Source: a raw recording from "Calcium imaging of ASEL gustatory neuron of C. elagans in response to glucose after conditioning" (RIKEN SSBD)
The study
Adult worms were fed overnight on NaCl-free plates with 100 mM glucose (conditioned) or without (naive). ASEL was then imaged in a microfluidic device while glucose at the nose was stepped down and back up. The collection compares naive wild type, conditioned wild type and conditioned unc-13(e51), a synaptic transmission mutant.

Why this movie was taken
It is one recording from the conditioned wild-type group, not chosen for what it shows. The head is filmed with the FRET calcium indicator YC2.60 in ASEL. Same field in three panels: CFP (left), YFP (middle, same grey scale), YFP/CFP ratio (right; blue 1.6 or less, lower calcium, to red 4.0 or more, higher calcium; brightness follows total fluorescence). 241 frames, about 0.545 s apart, about 131 s; 0.4 µm per pixel. Glucose starts at 15 mM, goes to 0 mM at about frame 101 (54 s) and returns to 15 mM at about frame 201 (109 s); switch frames are inferred from the protocol. Images are background-subtracted and smoothed, with no motion, bleaching or bleed-through correction. Colour at dim edges or in autofluorescent tissue is not a calcium readout; movement and focus also change brightness.

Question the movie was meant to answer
Does the ASEL YFP/CFP ratio change when glucose is removed or returned in a conditioned worm, and if so, when and in which direction?

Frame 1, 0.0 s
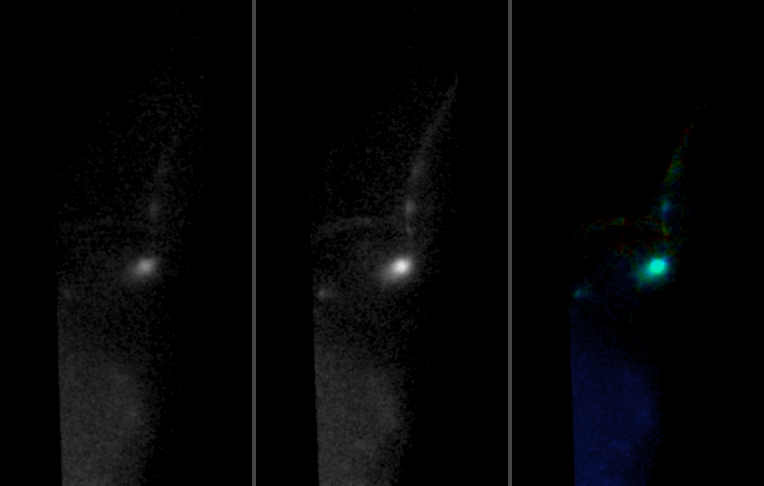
ASEL, the left member of the ASE taste neuron pair, is sitting at a modest calcium level in steady 15 mM glucose, before any step. Its soma has a YFP/CFP ratio in the lower-middle of the scale, roughly 2.3 to 2.5. This single frame gives a starting level but cannot show whether the cell is steady.

From the soma, the dendrite reaches toward the nose, where ASE's ciliated ending samples the outside. A fainter process arcs across the head, probably the axon in the nerve ring, where ASE contacts interneurons such as AIY, AIA and AIB. The diffuse low-ratio tissue behind is probably autofluorescent intestine, so it says nothing about calcium.

From other work, ASEL is an ON cell for NaCl: rising salt drives receptor guanylyl cyclases, cGMP opens TAX-2/TAX-4 channels, and depolarization admits calcium. How it senses glucose is less clear. In YC2.60, calcium binding brings CFP and YFP together, so FRET raises YFP and lowers CFP.

The experiment asks whether ASEL, after a night of feeding on high glucose without NaCl, responds to glucose removal or return. Comparison with unc-13 should help separate ASEL's own sensing from input that depends on synaptic vesicle release.

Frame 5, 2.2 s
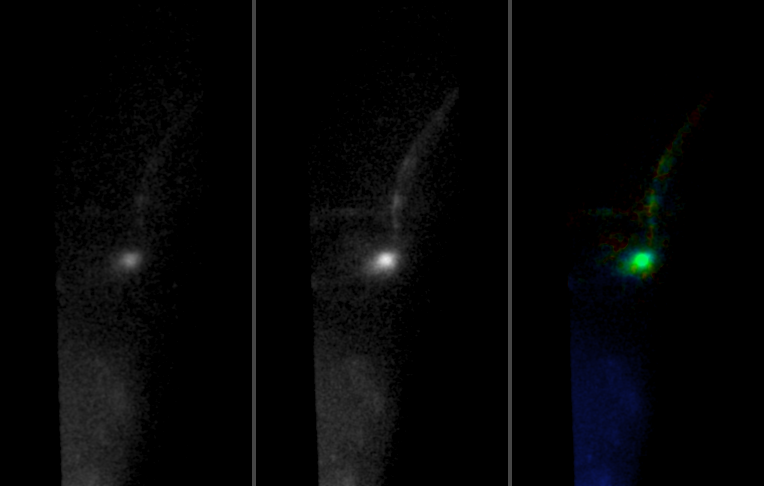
ASEL's calcium probably rises here while glucose is still steady at 15 mM, so this is not a response to the programmed step. The soma ratio goes from about 2.3 to roughly 2.6, with most of the climb between 0.5 and 1.1 s, and it then holds through 2.2 s. CFP in the soma dims while YFP stays bright, the opposing change expected when YC2.60 binds calcium. The dendrite and probable axon are too dim to show where a calcium change began.

The cause is uncertain. ASEL may be depolarizing spontaneously, receiving input linked to the head movement that shifts the soma and bends the dendrite, or reacting to the start of illumination. Movement between the two emission paths, or early loss of CFP fluorescence, could also raise the ratio without calcium.

The starting level was therefore not a settled baseline. Any response to glucose removal must be judged against the ratio just before 54 s.

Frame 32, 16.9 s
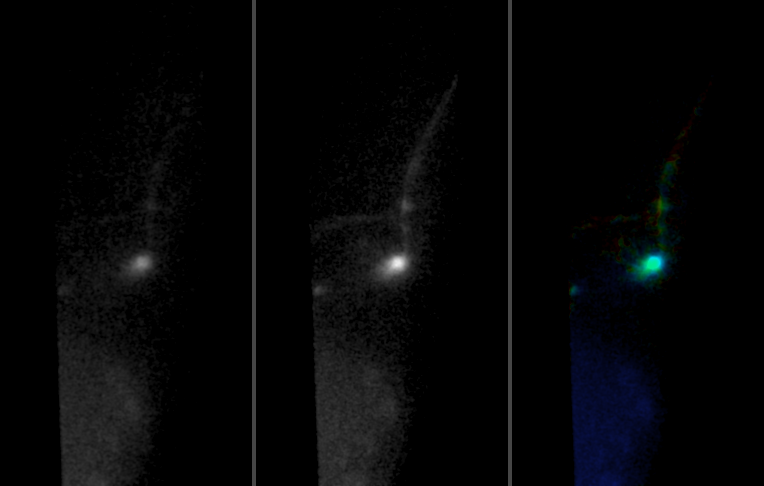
ASEL's calcium is probably fluctuating without any programmed change in glucose. The early rise does not last: the soma ratio falls from about 2.6 to 2.2 by 4.4 s and about 2.1 by 7.1 s, stays there to 8.7 s, then recovers to about 2.4 at 12.0 s. A second, shallower fall takes it to about 2.15 between 14.7 and 16.4 s before it returns to nearly 2.4 at 16.9 s. CFP brightens during the first fall while YFP changes little, which fits calcium leaving YC2.60 but is not decisive.

This reversal weakens the earlier idea that progressive CFP loss raised the ratio. Spontaneous channel activity, or input from the circuit, could move calcium over these seconds, with pumps and exchangers clearing it between rises. The last step up is the least secure: it takes one half-second frame, as the head shifts and the dendrite straightens, so movement or focus may contribute.

A second bright spot, probably another labelled cell or process, was at the field edge at the start and returns with this movement. A glucose response must therefore stand out from swings of roughly 0.5 ratio units.

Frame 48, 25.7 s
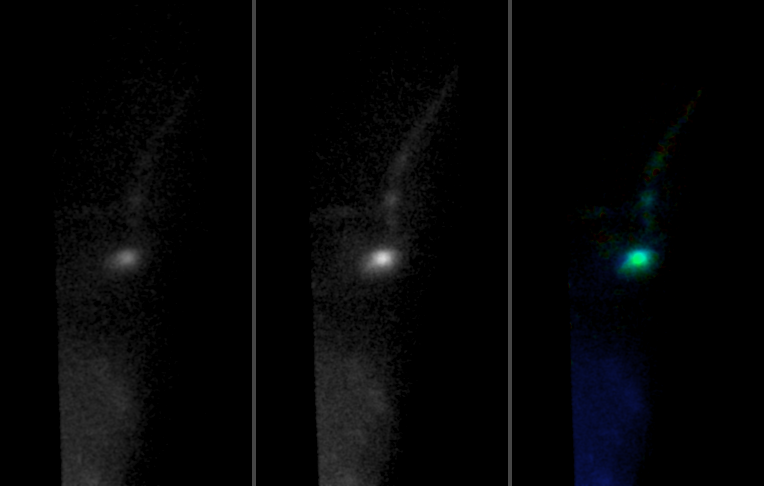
ASEL's calcium probably swings again while glucose is held at 15 mM. The soma ratio slips from about 2.4 to roughly 2.2 by 19.6 to 21.3 s, climbs to about 2.6 by 24.0 s, and is easing back toward 2.5 at 25.7 s. During the climb the soma's YFP stays bright while its CFP is relatively dim, which fits more calcium bound to YC2.60.

The rise takes about 3 s, which would suit modest calcium entry outpacing pumps and exchangers, though the cause could be ASEL's own channel activity or circuit input. The swings so far are too few and uneven to call a rhythm. The last decline is less secure: by 25.7 s the soma has shifted, both emissions have dimmed and its outline is softer, so a focus change may contribute.

Repeated rises before the step show that a single upswing after 54 s would not by itself demonstrate a glucose response; its timing and size must both stand out.

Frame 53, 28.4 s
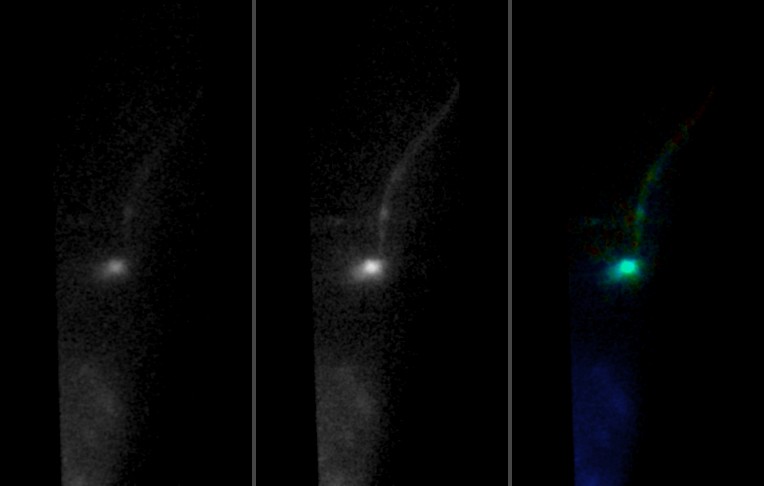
ASEL's calcium is probably settling after the rise that peaked near 24 s, with pumps and exchangers removing calcium faster than it enters. The soma ratio drops from about 2.5 to nearly 2.35 within the first half second, then eases to about 2.3 by 27.3 s and stays there through 28.4 s. This level lies within the range ASEL has already visited, so the cell is returning toward its earlier state rather than entering a new one.

The soma becomes more compact and its CFP brighter, while YFP stays strong. Since the ratio remains low as the soma sharpens, blur alone is a less likely cause of the decline flagged at 25.7 s. A focus shift could still contribute, because both emissions recover brightness together.

The dendrite bends as the head moves, but its CFP is too weak for its patchy ratio to show calcium travelling along it. Glucose is still 15 mM, so this fall is background activity, and a similar drop after removal would be weak evidence of a response.

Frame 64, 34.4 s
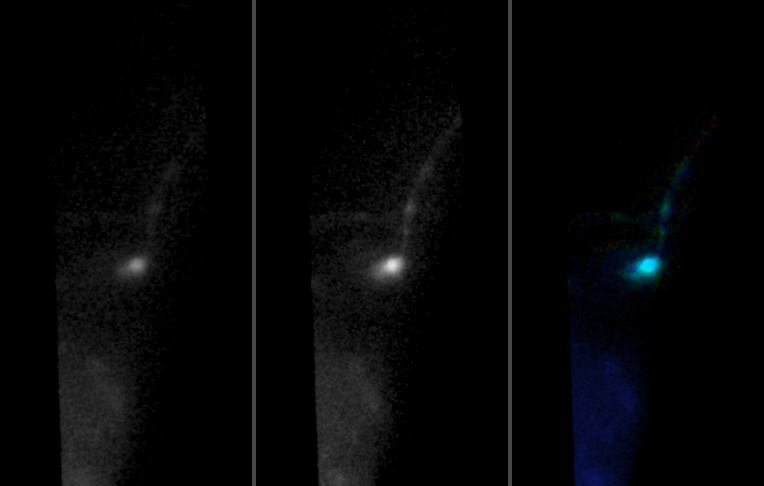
ASEL's calcium makes at most a small rise, still in steady 15 mM glucose, then slides to the low end of its range. The soma ratio goes from about 2.3 to roughly 2.5 at 29.5 s, drops back to 2.3 at 30.0 s, returns to 2.5 at 30.6 s, and then falls through about 2.3 at 31.7 s to 2.1 at 34.4 s. The uneven rise is only a few times larger than the frame-to-frame scatter, so the steady fall that follows is the firmer event.

The soma barely moves until 33.3 s, and its CFP brightens as the ratio falls. Head movement is therefore a weaker explanation for most of the decline, although the last drop coincides with a head shift.

A brief, weak depolarization admitting a little calcium, followed by clearance as entry wanes, would fit. YC2.60 binds calcium tightly and could itself lengthen the decay. Whether ASEL's own channels or circuit input sets the level remains open.

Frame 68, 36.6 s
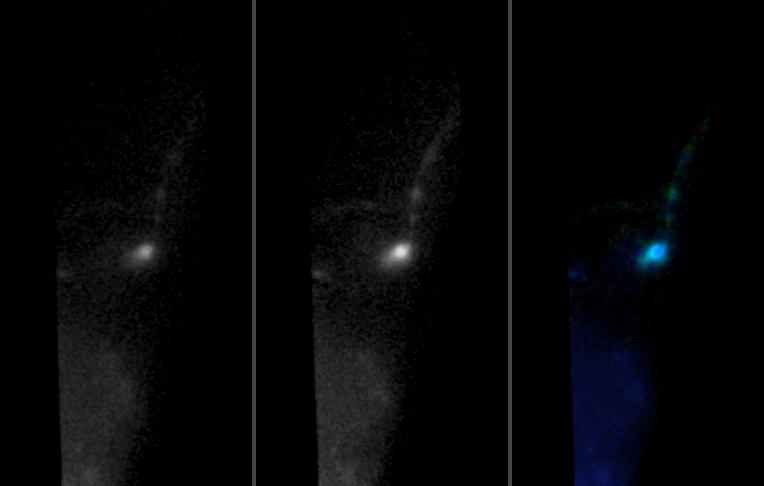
ASEL's calcium probably keeps falling, to the lowest level so far, while glucose is still 15 mM. The soma ratio goes from about 2.1 to roughly 2.05 by 35.5 s and just under 2.0 by 36.6 s, slightly below the earlier floor. The decline runs in one direction, unlike frame-to-frame flicker, and both emissions stay bright, so simple dimming does not explain it.

The likely balance is continued removal by pumps and exchangers with less calcium entering, perhaps because ASEL is less depolarized or some tonic excitatory input has eased. That remains a guess, since voltage and synaptic input are not recorded.

The head advances, carrying the soma and dendrite together, and the core now reads lower than the trailing rim. That unevenness could come from movement or imperfect alignment of the two emissions rather than a calcium gradient within the cell, and may exaggerate the drop. A rise after glucose removal could therefore be partly recovery from such a trough.

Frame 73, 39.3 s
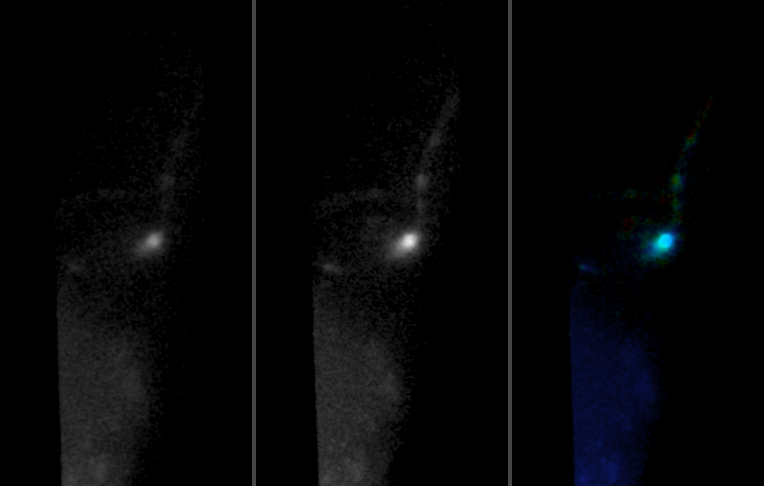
ASEL's calcium probably stops falling and stays near the bottom of its range, with entry and removal roughly balanced while glucose is still 15 mM. The soma ratio recovers from just under 2.0 to about 2.05 by 37.1 s, hovers near there through 38.2 s, and edges up to about 2.1 by 39.3 s. That is small and unsteady, so it does not show a new burst of calcium entry.

The sharp mismatch between the soma's core and trailing rim at 36.6 s softens, then varies as the head keeps advancing. This supports the view that movement exaggerated the lowest reading, although the ratio stays low over several frames, so the trough itself is probably real. The slight recovery could be weak calcium entry through ASEL's own channels or a small focus change. ASEL is thus heading toward the glucose step from a low but still unsettled level.

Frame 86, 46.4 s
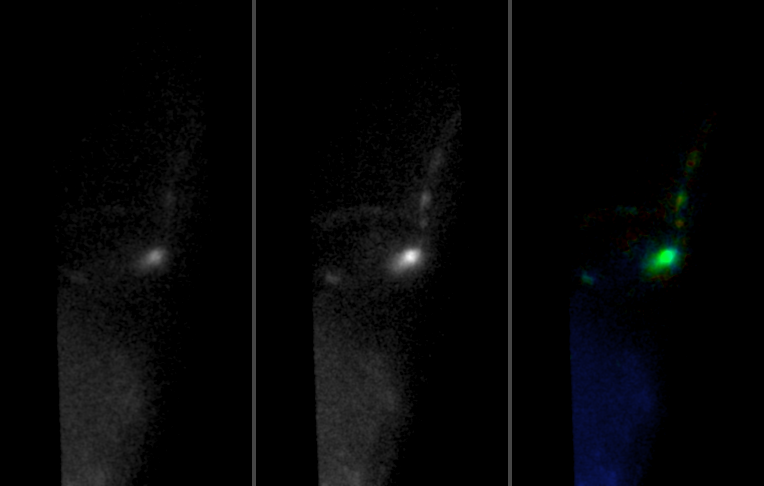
ASEL's calcium probably climbs out of its trough to the highest level so far, still about 8 s before glucose is due to fall, so this too is background activity. The soma ratio stays near 2.1 to 2.2 through 41.5 s, reaches roughly 2.4 by 42.6 s, pauses through 44.2 s, then rises to about 2.7 by 45.3 s and stays close to that at 46.4 s. CFP in the soma dims while YFP remains bright, as expected if more YC2.60 binds calcium.

The two-step climb suggests successive bouts of calcium entry, each outpacing removal, but whether ASEL's own channels or circuit input drive them is unknown. The second labelled spot also drifts upward in ratio. It is dim, so this could reflect shared input or a shared optical change as the head draws back slightly, though the autofluorescent tissue stays low.

ASEL now approaches the step from a high level, so an early fall after 54 s could simply be clearance of this rise.

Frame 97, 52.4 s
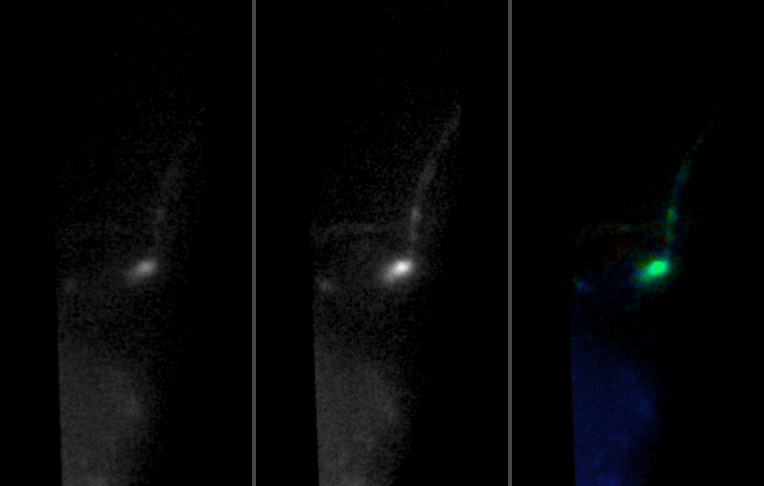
ASEL's calcium probably stays high for several seconds and then drops, about 2 s before the inferred glucose step. The soma ratio holds near 2.65 with a small dip at 48.0 s, reaches about 2.8 at 49.7 to 50.2 s, then falls to roughly 2.65 by 51.3 s and 2.45 at 51.9 s, and is about 2.55 at 52.4 s. This high phase outlasts the earlier rises, suggesting that sustained or repeated calcium entry kept pace with removal before entry weakened.

The soma's peak is uneven, and the head draws back by 52.4 s, so movement may exaggerate both the peak and the drop. The dendrite and second labelled spot also read lower at the end. That could reflect a shared calcium fall, but both are dim and a focus shift could do the same.

ASEL thus meets the step from an unsettled level that may be falling or starting to turn. A modest change in either direction after 54 s would not by itself show a response to glucose removal; an abrupt rise beyond this range would be more informative.

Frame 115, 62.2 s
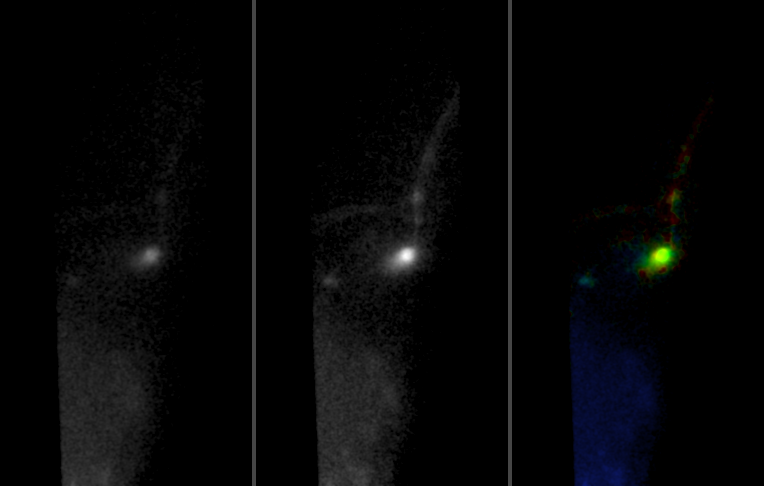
ASEL probably responds to glucose removal with abrupt calcium entry, reaching the highest level so far. The soma ratio drifts from about 2.55 at 52.4 s to 2.8 at 54.0 s and dips to 2.6 at 54.6 s, so this first upswing may be background. It then jumps to nearly 3.2 at 55.1 s and 3.5 by 56.2 s, peaks near 3.6 at 59.5 s, falls to about 2.9 by 61.1 to 61.7 s, and is turning up again at 3.2 by 62.2 s. During the jump soma CFP dims while YFP brightens, the soma hardly moves, and the autofluorescent tissue stays low, which argues against a general optical change.

The half-second jump exceeds the earlier background range of about 2.0 to 2.85 and comes within about a second of the inferred switch, so chance is possible but less likely. Glucose loss may depolarize ASEL through its own sensory pathway, and regenerative calcium-channel opening would suit the sudden onset; NaCl evokes all-or-none, EGL-19-dependent depolarization in ASEL (PMC6401061). The dip at 61 s shows that entry is not held steady.

The dendrite rises with the soma, as expected within one cell. The second labelled spot also rises, so shared input remains possible.

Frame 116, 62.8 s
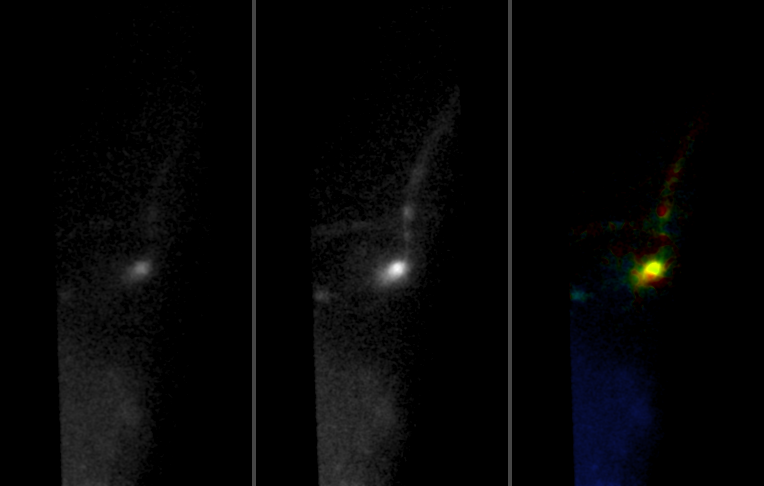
ASEL's calcium is climbing back about 8 s after glucose removal, continuing the recovery from its dip near 61 s. The soma ratio goes from about 3.2 to roughly 3.3 to 3.4, approaching but not reaching the 3.6 peak at 59.5 s, with soma CFP dimmer and YFP still bright.

Renewed calcium entry could do this, since the rise began in the previous half second while the soma was nearly still. In this step, however, the head draws back, carrying the soma and dendrite with it, and the soma's trailing side now reads higher than its core. That probably reflects imperfect alignment of the two emissions during movement, so part of this last increase may be optical. The second labelled spot barely changes, giving no support for shared input here.

The safer reading is a wavering elevation, with bouts of entry alternating with removal, rather than a steady plateau or a separate second response.

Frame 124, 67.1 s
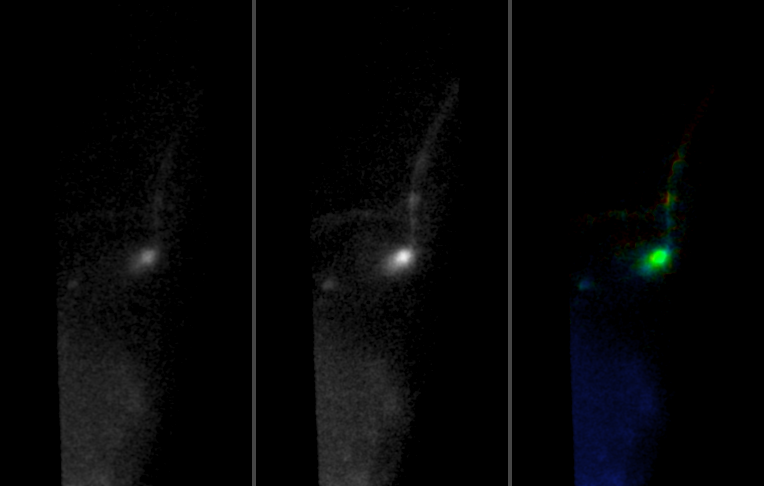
ASEL's calcium falls back while glucose is still absent, so glucose loss alone is not holding it at a steady high level. The soma ratio drops from about 3.3 to 3.2 by 63.3 to 63.9 s and 2.9 by 64.4 s, then eases to roughly 2.7 by 66.6 to 67.1 s, a little below the dip near 61 s. Soma CFP recovers somewhat while YFP dims slightly, as expected when calcium leaves YC2.60. Most of the drop comes before the head's clear advance at 67.1 s, so movement is a weak explanation for it.

A fast fall that then slows suits reduced calcium entry with continued clearance by pumps and exchangers. Adaptation of the sensory pathway, channel inactivation or fading circuit input could each reduce entry. The dendrite and second labelled spot also end lower, though both are dim.

So far the activity after removal has come in bouts over roughly 10 s, and calcium is now back within the upper part of its pre-step range.

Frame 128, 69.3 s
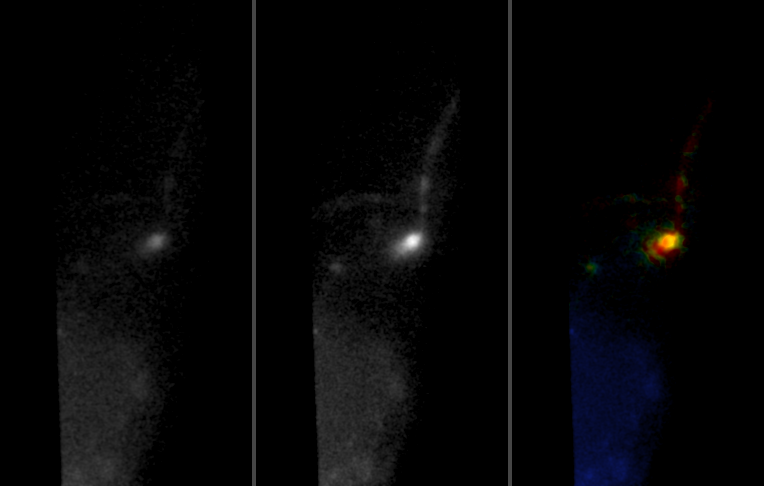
ASEL's calcium surges again about 13 s after glucose removal, with no new programmed step, so the fall by 67.1 s was a dip and not the end of the activity. The soma ratio goes from about 2.7 to 3.2 by 67.7 s, 3.3 to 3.4 by 68.2 s and roughly 3.7 by 68.8 s, then holds near 3.6 at 69.3 s, matching or slightly exceeding the first peak. Soma CFP dims while YFP brightens, and most of the climb comes before the larger head advance in the last half second. The still higher trailing rim may reflect misalignment.

Renewed entry within 2 s suits another depolarization. Glucose loss may leave ASEL more excitable, enlarging its earlier spontaneous swings, or the circuit may be driving it repeatedly. The dendrite rises with the soma, and the second labelled spot also rises while the autofluorescent tissue stays low. This fits shared input but, given the spot's dimness, does not establish it.

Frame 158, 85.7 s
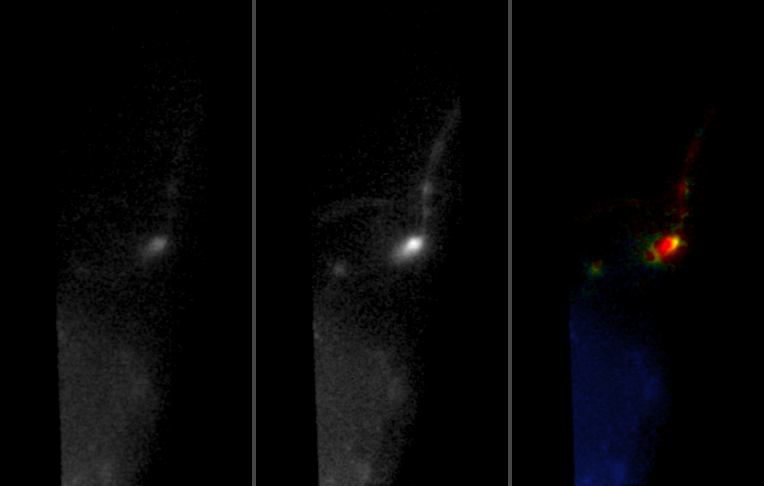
ASEL's calcium stays high for another 16 s without glucose, so the second surge has become a long elevated phase, unlike the first bouts, which were over in about 10 s. The soma ratio settles at about 3.7 to 3.8 by 70 s and creeps up to roughly 3.8 to 3.9 by 78 to 79 s. It then fluctuates between about 3.6 and 3.9 and reaches nearly 3.9 to 4.0 at 85.7 s. It never falls back toward the pre-step range, and the smaller swings are no larger than frame-to-frame scatter at this dim CFP level.

Continued or repeated calcium entry must be offsetting clearance. Glucose removal may keep ASEL's sensory pathway active or make the cell more excitable, and circuit drive could also sustain it. Soma CFP stays low and YFP high throughout, so the elevation is not a matter of one signal simply dimming. The dendrite stays high too, and the second labelled spot, though noisy, remains above its pre-step level. That is compatible with shared input but cannot show it.

If glucose loss is the cause, its direction is opposite to ASEL's known ON response to NaCl. Glucose return will test whether this state depends on glucose's absence.

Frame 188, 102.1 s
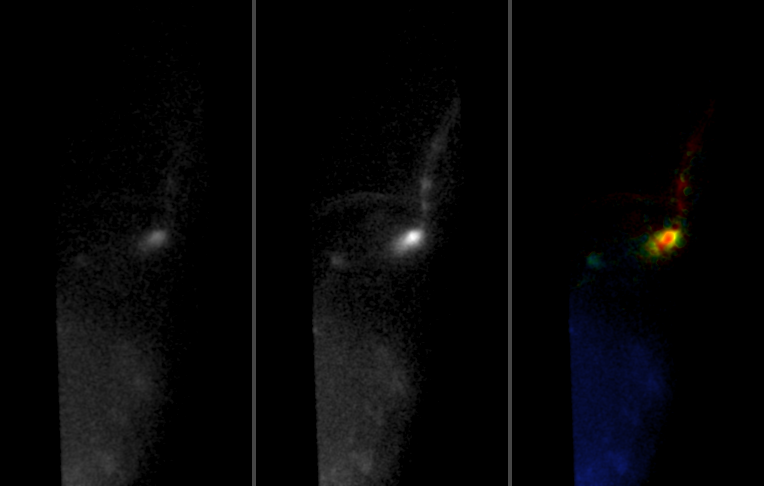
ASEL keeps its calcium high to about 48 s after glucose removal, but the level wavers and sags slightly below its earlier crest. The soma ratio eases from about 3.9 to 3.7 by 88.4 s, stays mostly between 3.5 and 3.8 through 97.7 s, slips to about 3.4 to 3.5 around 99 to 102 s, and is near 3.7 at 102.1 s. Even its lowest value stays well above the pre-step range, so the elevation is lasting.

Calcium entry must still nearly match removal by pumps and exchangers. The slight sag could be partial adaptation or partial channel inactivation; uncorrected bleaching might add to it. The ups and downs could be bouts of depolarization on a raised baseline, but most are close to the frame-to-frame scatter, so they are not secure events.

The dendrite stays high, and the second labelled spot generally remains above its pre-step level, though single frames vary widely. It therefore argues neither clearly for nor against shared input. Glucose has not yet returned, so any drop after 109 s must exceed these swings of about 0.4.

